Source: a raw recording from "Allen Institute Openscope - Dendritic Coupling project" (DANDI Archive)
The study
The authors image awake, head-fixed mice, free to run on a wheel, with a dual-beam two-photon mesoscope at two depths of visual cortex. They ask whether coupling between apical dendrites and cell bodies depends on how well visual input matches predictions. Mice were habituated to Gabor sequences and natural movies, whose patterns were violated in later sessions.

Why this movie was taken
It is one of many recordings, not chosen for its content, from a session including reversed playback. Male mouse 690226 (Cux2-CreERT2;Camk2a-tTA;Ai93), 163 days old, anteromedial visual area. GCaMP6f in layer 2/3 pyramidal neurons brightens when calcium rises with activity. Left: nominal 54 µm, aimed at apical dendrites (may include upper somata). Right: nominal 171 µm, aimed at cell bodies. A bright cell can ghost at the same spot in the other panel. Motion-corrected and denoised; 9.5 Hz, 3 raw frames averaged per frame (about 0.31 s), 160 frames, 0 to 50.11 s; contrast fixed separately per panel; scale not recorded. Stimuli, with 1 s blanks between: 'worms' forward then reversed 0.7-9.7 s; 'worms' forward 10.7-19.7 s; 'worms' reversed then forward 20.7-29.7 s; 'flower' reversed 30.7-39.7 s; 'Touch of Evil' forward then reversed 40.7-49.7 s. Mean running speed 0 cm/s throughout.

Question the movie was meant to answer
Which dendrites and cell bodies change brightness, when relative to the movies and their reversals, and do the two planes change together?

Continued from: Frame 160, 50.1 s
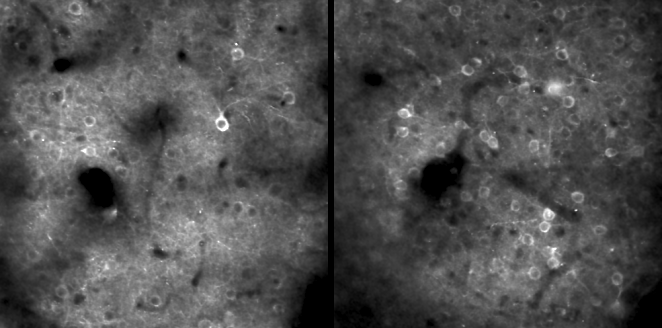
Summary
Layer 2/3 pyramidal neurons in AM integrate input arriving on basal and apical dendrites. Their spikes can backpropagate and, with local dendritic events, raise the calcium that GCaMP6f reports. Here activity was sparse: a few cells burst repeatedly while most ringed somata stayed steady.

Two deep neurons had probable tufts above them. The first fired strongly at 3.5 and 47.6 s. The patch neuron, whose blurred soma lies by the large vessel, fired at 1.6, 4.7, 8.2, 15.8, 26.8, 35.0 and 48.2 s, each time with its deep dendrites and a shallow branch. The edge neuron was bright at 0 s and flared near 5, 8.5, 11.3, 27 and 42 s; three flares began in the same averaged frame as the patch neuron's. Three other deep somata fired together at 24.0–24.6 s. A layer 2 neuron burst at 10.4, 25.8 and 40.7 s within its own plane. Superficial edge branches lit repeatedly, most strongly at 28, 36 and 45 s.

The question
Partly answered. The movie shows which structures changed and when, but not why. The planes changed together in the first neuron's strong bursts and in all seven patch-neuron events; the edge neuron's coupling varied. Often only one plane changed: superficial at 10.4, 25.8, 28, 36 and 45 s, deep at 24.3 and 30.9 s. Pairings rest on position, shape and repeated timing, since no trunk was traced. Neither plane showed a consistent rise in active area after clip onsets, offsets or presumed reversals. The layer 2 neuron's three large bursts each began 0.3–0.7 s after reversed playback ended, but the second depends on assuming equal halves. It also rose weakly at 20.5 s after a forward clip, not around 29.7 s, and fired mid-clip at 46.0 and 48.5 s. Repeated trials are needed.

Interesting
1. Soma–tuft coupling may vary within a cell. The edge neuron's deep dendrites brightened similarly at 11.3, 27.1 and 41.9 s, but the shallow branches above it brightened less than half as much in the last two. The first neuron's deep arbor lit at 1.6 s without its tuft. In slices, backpropagating spikes fail to evoke calcium in some layer 2/3 branches [PMC8979587]. Confidence is moderate, because spike counts are unknown and display is clipped. Patch-evoked trains during two-plane imaging would test it.

2. Dendritic calcium usually cleared before somatic calcium, as in the layer 2 neuron at 26.8 s; slower somatic kinetics are also reported in layer 5 cells [PMC6974354]. Yet some somata cleared within about 1 s. Volume, buffering, sensor load or continued spiking could explain this. Juxtacellular recording with imaging could separate them.

3. Rows of shallow puncta brightened at 5.0, 27.4 and 37.8 s, probably boutons on active axons, which could carry local or long-range excitation. Confidence is moderate to low, since they could be spines or dendritic beads. A presynaptic marker would identify them, and retrograde labelling could locate their source.

